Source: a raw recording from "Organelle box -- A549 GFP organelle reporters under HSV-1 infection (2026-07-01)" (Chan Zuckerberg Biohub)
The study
Live A549 human lung adenocarcinoma cells, each well carrying one GFP-tagged organelle marker, are left uninfected or infected with mCherry-tagged herpes simplex virus 1 (HSV-1) at MOI 3 and filmed on a spinning-disk confocal, to build a collection of organelle reporters with and without infection.

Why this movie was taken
It is one field of the uninfected control, well A5 (9 fields filmed with this marker; the infected well B5 has 16). Nobody chose it for what it shows. Four panels of one field: top left, GFP-tagged G3BP1, a marker for stress granules (maximum projection, which may not span the cells' whole depth); top right, label-free phase, one plane; bottom left, the virus's mCherry channel, one plane (no virus was added to this well); bottom right, Hoechst (DNA), one plane. Seven frames, at 0, 3, 6, 9, 12, 15 and 18 h after virus was added to the infected wells; 0.351 µm per pixel. Cells can move, divide or detach unseen between frames. Fluorescence is shown at fixed contrast with gamma 0.7, and the brightest parts can saturate. Bleaching, drift and focus are not corrected. Fields of one well may overlap and are not independent replicates.

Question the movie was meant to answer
Without virus, how do the G3BP1 signal, the cells and their nuclei look over 18 h, as a comparison for the infected well?

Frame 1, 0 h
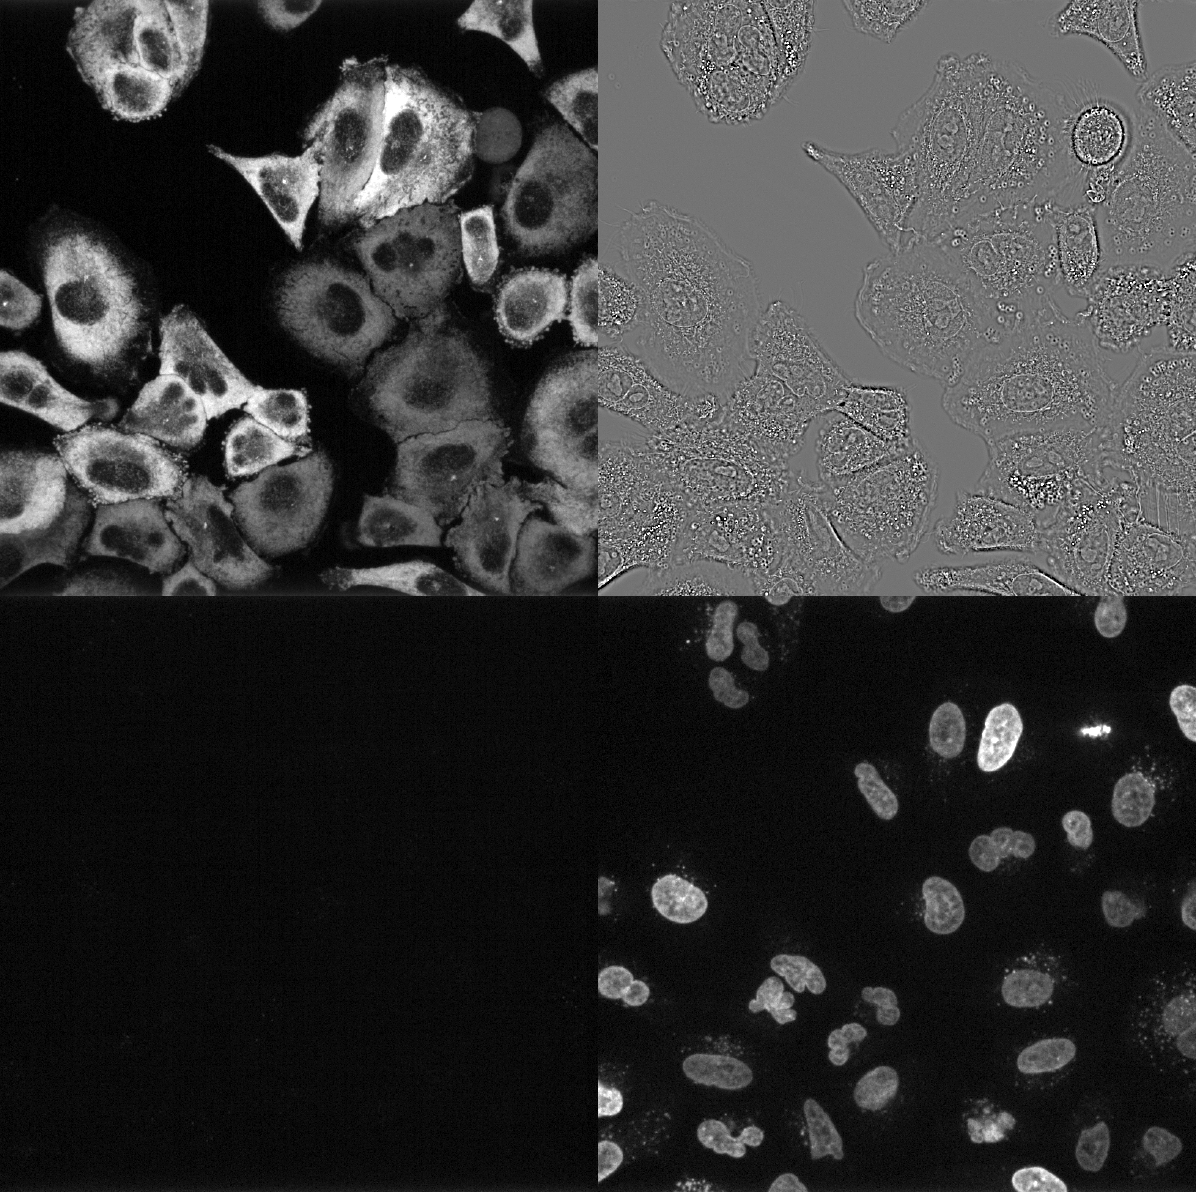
These A549 lung adenocarcinoma cells carry GFP-tagged G3BP1, an RNA-binding protein that normally lies dispersed in the cytoplasm. From other work, when stress such as viral double-stranded RNA sensed by PKR stalls translation initiation, ribosome-free mRNAs accumulate and G3BP1 condenses with them into stress granules. HSV-1 is known to counter this pathway, so this virus-free well shows what G3BP1, cells and nuclei do on their own.

At 0 h the cells look largely unstressed. G3BP1 fills the cytoplasm diffusely and is mostly kept out of the nuclei, with no cell showing the many bright cytoplasmic foci of a stress-granule response. Several cells hold one or two small puncta by or over the nucleus, too few to call stress granules. Brightness differs severalfold between neighbours, probably through unequal reporter expression and cell thickness. The mCherry channel is empty, as expected without virus.

The spread cells form a patchy sheet with open space to grow into, and they are cycling: one has rounded up with its chromosomes aligned in a compact metaphase plate. Many others have lobed or clustered nuclei, perhaps from earlier faulty divisions, so misshapen nuclei here cannot be blamed on infection. Faint Hoechst specks around some nuclei may be dye in lysosomes or mitochondrial DNA.

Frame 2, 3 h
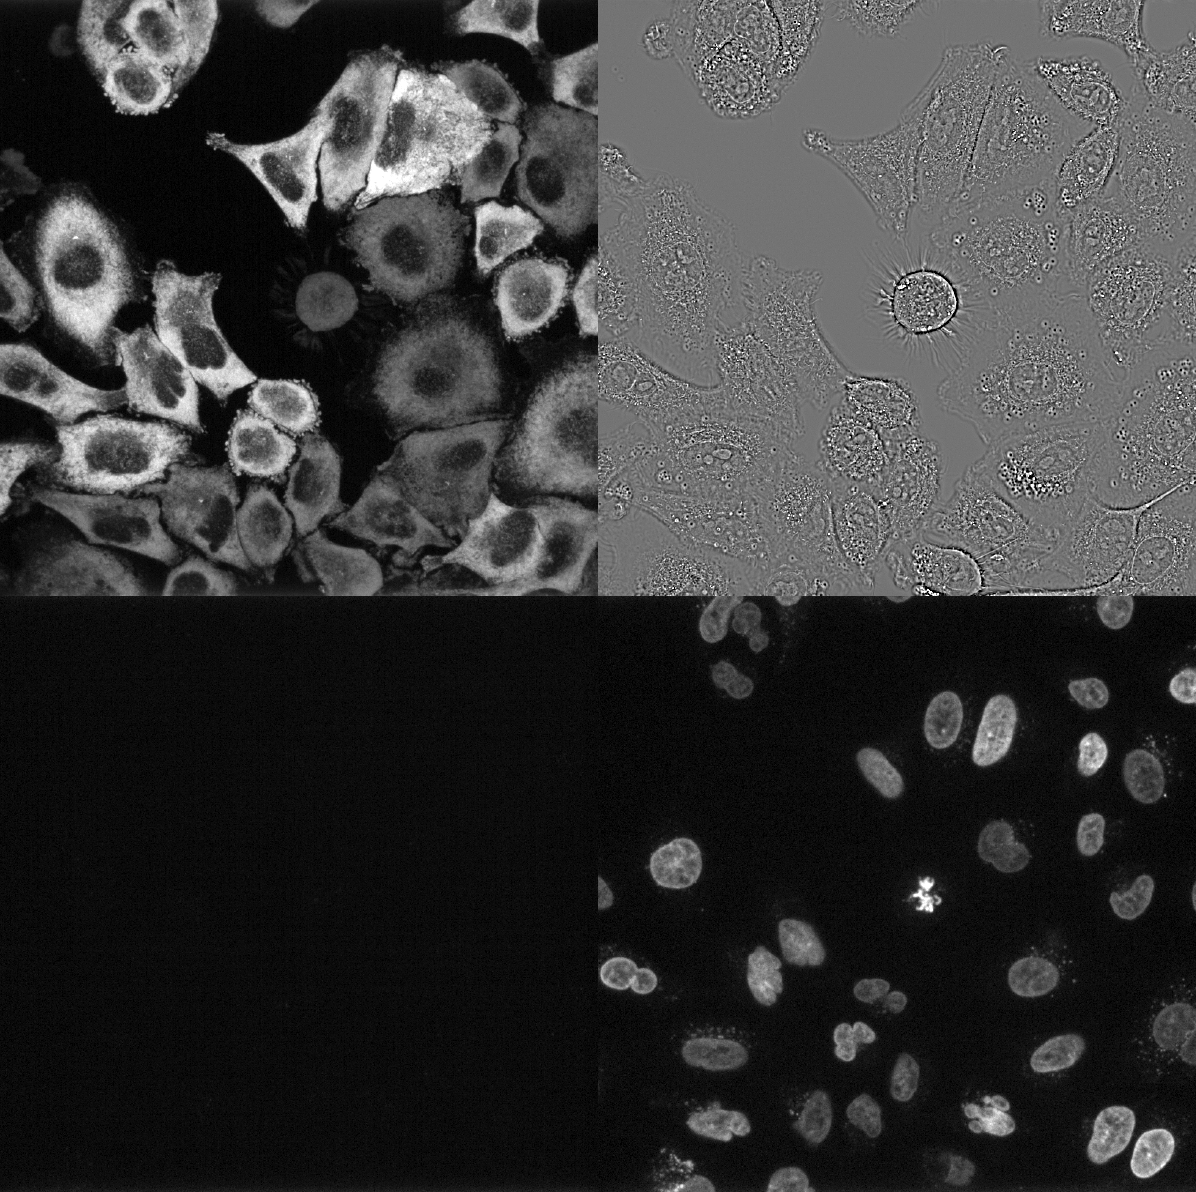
The uninfected cells keep dividing and moving, and G3BP1 shows no stress-granule response. The metaphase cell from 0 h has divided: two small, already flattened daughters with interphase nuclei lie in its place. A previously flat, dim cell at the edge of the open space has rounded up, leaving radial retraction fibres anchored to the substrate. Its chromosomes are condensed but not in a neat plate, consistent with prometaphase, although a tilted or multipolar spindle is possible. G3BP1 fills this cell evenly, as expected once the nuclear envelope has broken down. Lower in the sheet, two smaller cells replace one, probably another division missed between frames. Two bright cells now lie at the lower right where dim cells lay, so cells probably also cross the field border unseen.

Nuclear lobing is partly changeable: one dim cell's three lobes have closed up into two broad, overlapping lobes in Hoechst, and the G3BP1-excluded area has become rounder. This weakens my suggestion that faulty divisions explain such shapes; deformable nuclei could contribute. G3BP1 remains diffuse with only occasional puncta, and the mCherry channel is still empty.

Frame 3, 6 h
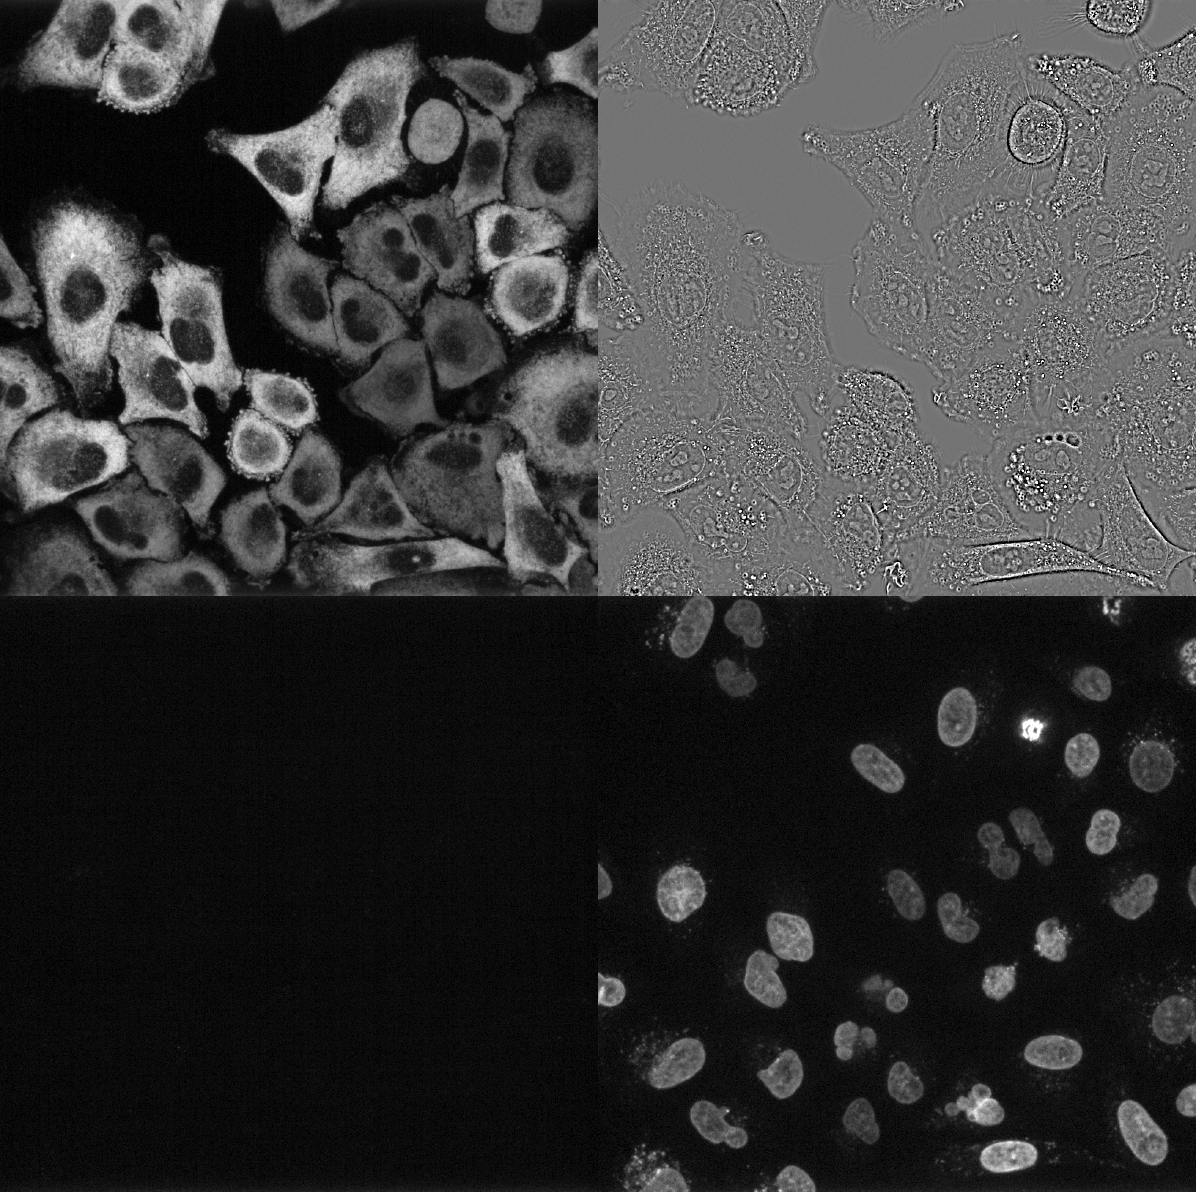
The uninfected sheet is proliferating quickly, with at least three divisions probably completed in this interval. The prometaphase cell from 3 h has been replaced by two flat cells, which favours a two-way division over the multipolar spindle I considered. Two large, dim cells beside it have also each given way to a smaller pair. One pair has compact, rough-edged nuclei that exclude G3BP1 only weakly, consistent with early G1, when the rebuilt envelope is still re-sorting proteins; the other pairs exclude it more clearly.

Some daughters already have notched or two-lobed nuclei, so lobing can accompany mitotic exit without infection. Two more cells have rounded up with condensed chromosomes. One, probably the former brightest cell, has a chromosome ring, suggesting a prometaphase rosette or a plate seen end-on.

G3BP1 stays diffuse, even in mitosis, with only scattered puncta. One cell has round G3BP1-free spots without Hoechst beside its nucleus, probably vacuoles rather than micronuclei. mCherry remains empty.

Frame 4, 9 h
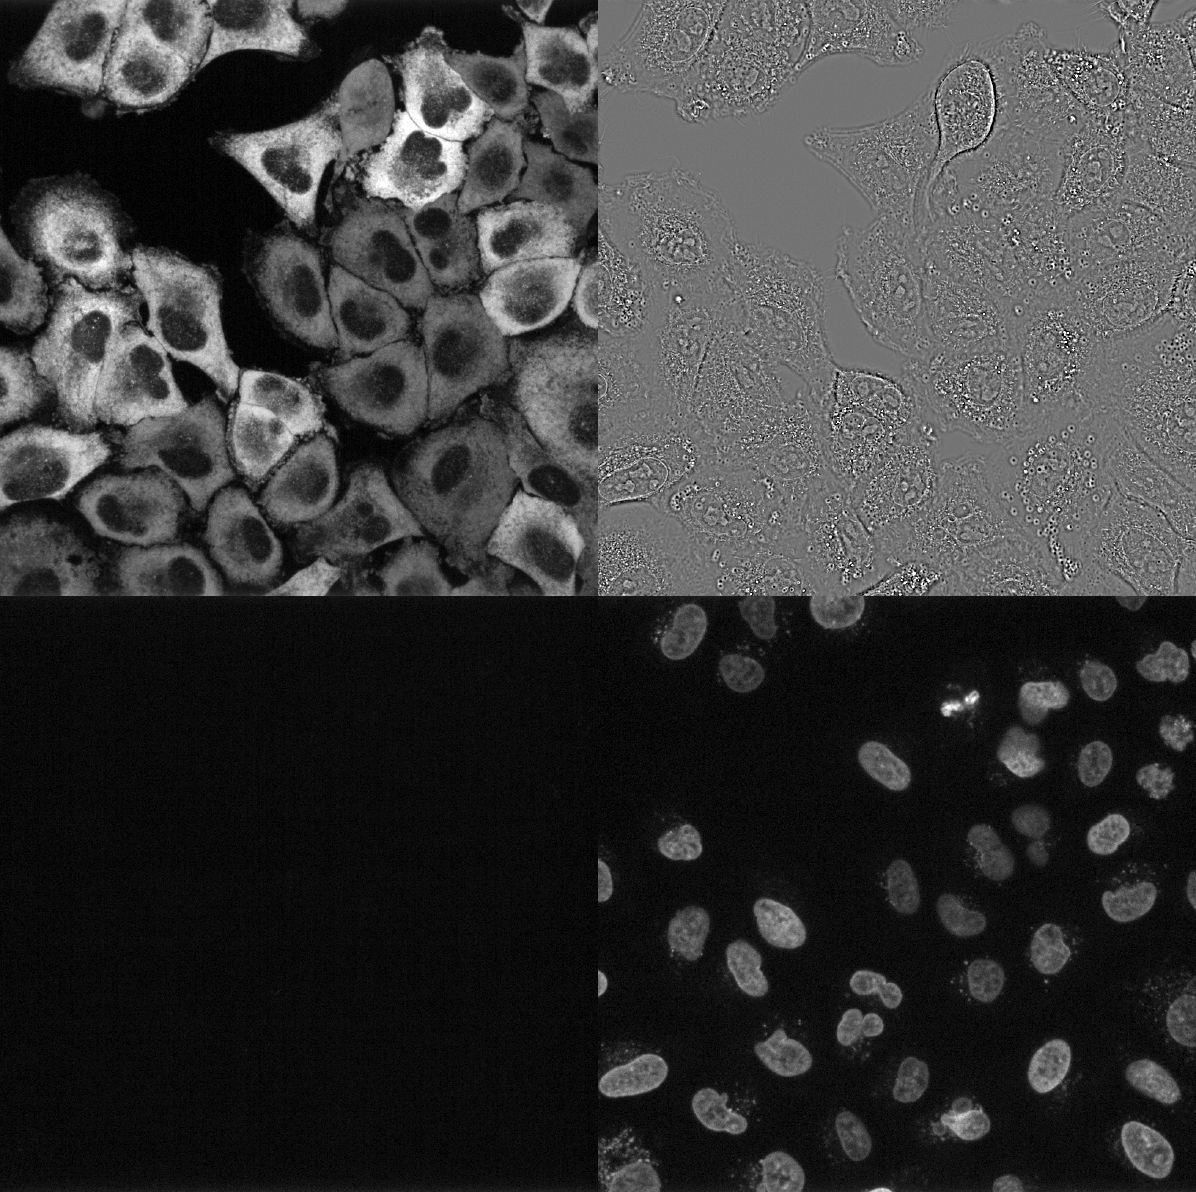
The uninfected sheet keeps proliferating without condensing G3BP1 into stress granules. The ring-chromosome cell has been replaced by a very bright pair with lobed nuclei, so its mitosis probably ended in a two-way split. The elongated cell beside it has apparently rounded up, trailing an attached tail; its condensed chromosomes form an uneven bar, too ambiguous in one plane to distinguish metaphase from early anaphase. G3BP1 looks dimmer there than in the flat parent, possibly because the projection misses much of a tall cell.

Another large, dim cell has given way to two smaller ones whose clumpy nuclei only weakly exclude G3BP1, as in early G1. The similar pair from 6 h now has smoother nuclei and clearer exclusion, supporting that interpretation. The tall cell at the left free edge has probably divided too.

In one dim pair, one nucleus's lobes have joined while its neighbour's have separated, so lobing is dynamic without virus. The vacuole-like spots have disappeared, and mCherry remains empty.

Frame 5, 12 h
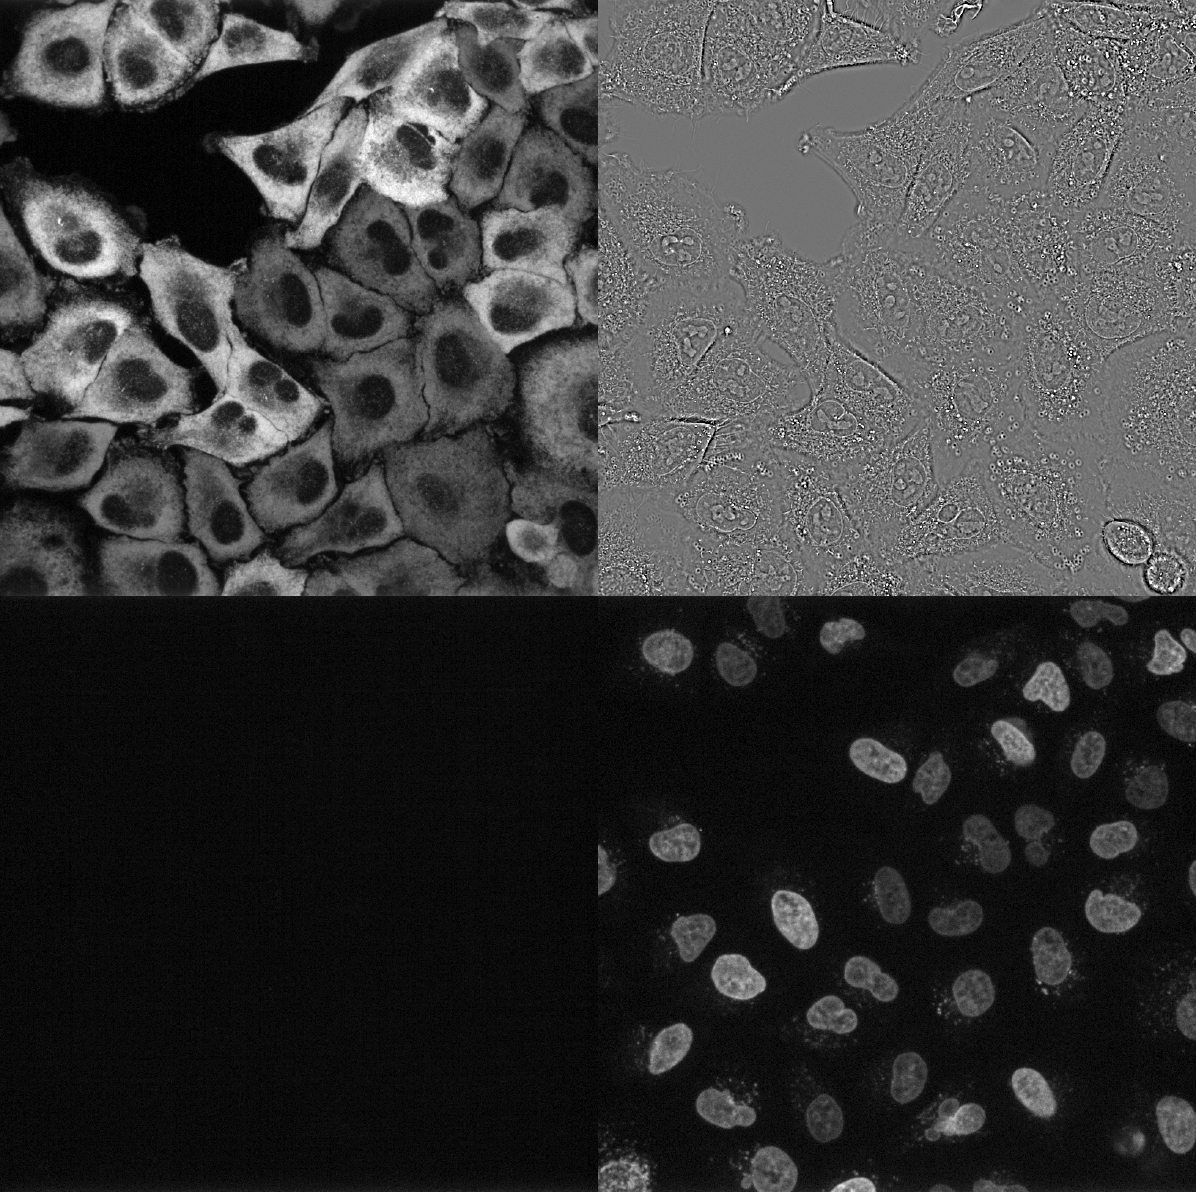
The uninfected cells are completing divisions and spreading into open space, with G3BP1 still diffuse. In place of the tailed mitotic cell lie two flat, elongated cells along the free edge, each with one interphase nucleus, so it probably divided in two. Both look brighter in G3BP1 than the rounded parent did, supporting the idea that the projection missed much of the tall cell.

The clumpy early-G1 nuclei have smoothed and exclude G3BP1 more clearly, again fitting envelope rebuilding. The compact central pair has flattened and joined its neighbours, yet keeps two-lobed nuclei, while a lobed nucleus to its left has become rounder; lobing can thus persist or resolve without virus.

A bright flat cell near the lower corner has been replaced by two small, round, touching cells. These are probably daughters just after cytokinesis, but their DNA is blurred or out of plane, so rounding during death cannot be excluded. The few bright puncta are too sparse for stress granules, and mCherry remains empty.

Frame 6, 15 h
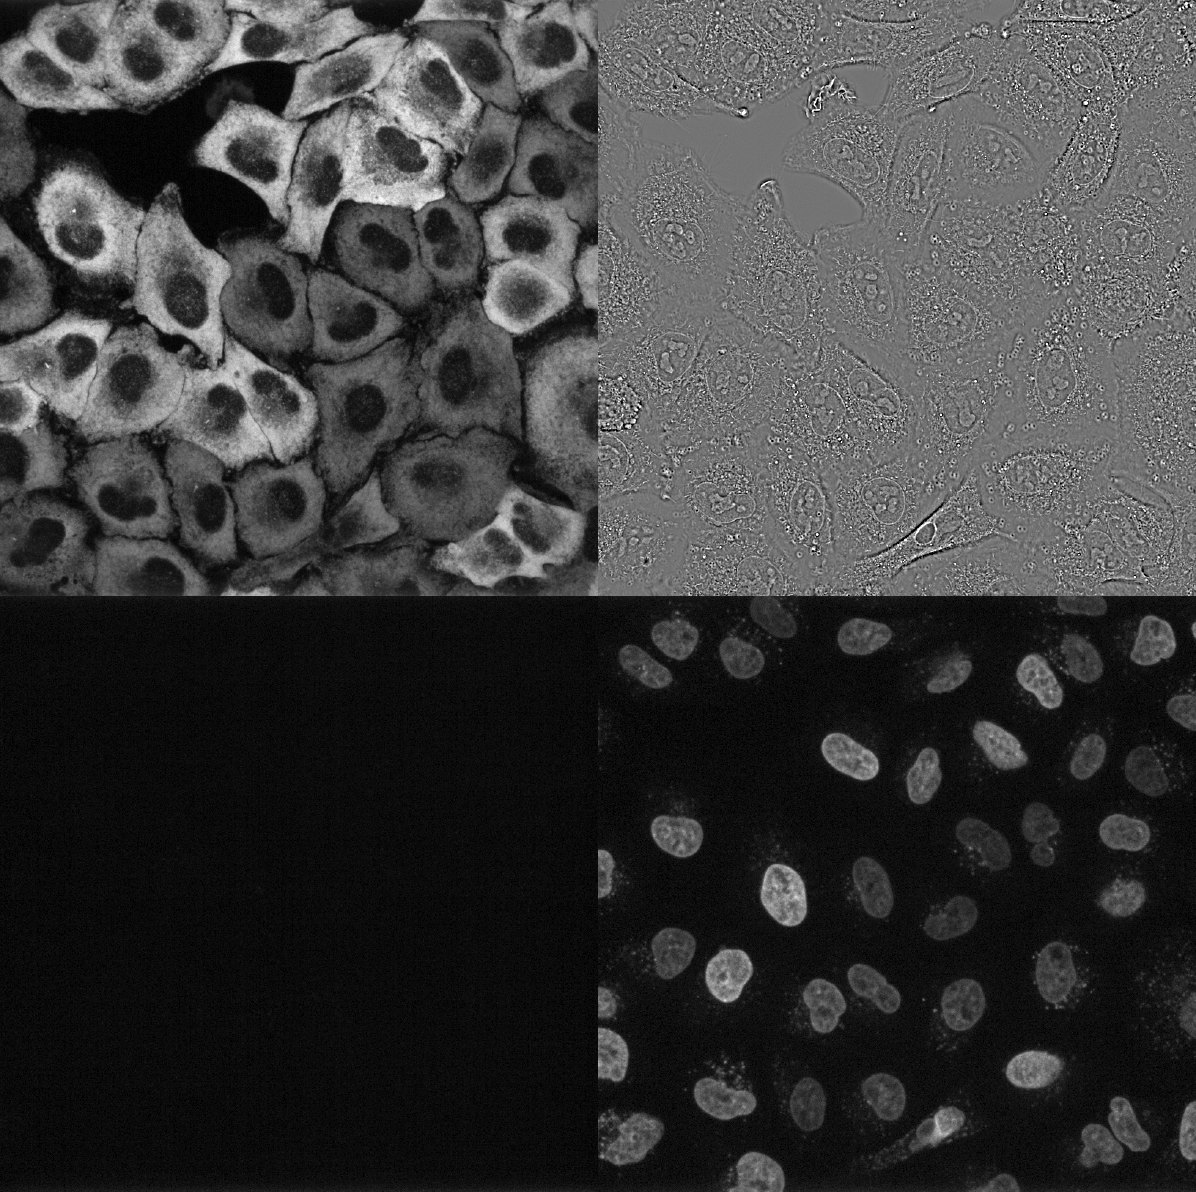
The uninfected cells keep dividing and closing the open space, still without stress granules. The two round, touching cells have flattened into bright neighbours with interphase nuclei, so they were daughters after cytokinesis and the death I left open is unlikely. Their nuclei are already notched, as in earlier pairs. At the upper left, two smaller cells now replace one, probably a division completed unseen.

A bright cell at the right has contracted. Its nucleus is clumpy, excludes G3BP1 less sharply and covers about 190 µm² in this plane, down from about 270 µm² at 12 h. The cell lacks the strong phase rim and bright condensed DNA of the earlier mitotic cells, so this may be early mitotic entry, though thick cytoplasm around the nucleus would also blur exclusion.

A dim cell with a multilobed nucleus has narrowed to a spindle with smeared Hoechst signal. Neighbours may be squeezing it, or it may be failing; one frame cannot tell.

The central pair's nuclear lobes are less separate, while a dim cell nearby keeps a detached-looking lobe. A G3BP1 punctum beside one left-hand nucleus persists from 12 h, and the cell below, its probable sister, has one in the same juxtanuclear zone; neither has multiplied. mCherry remains empty.

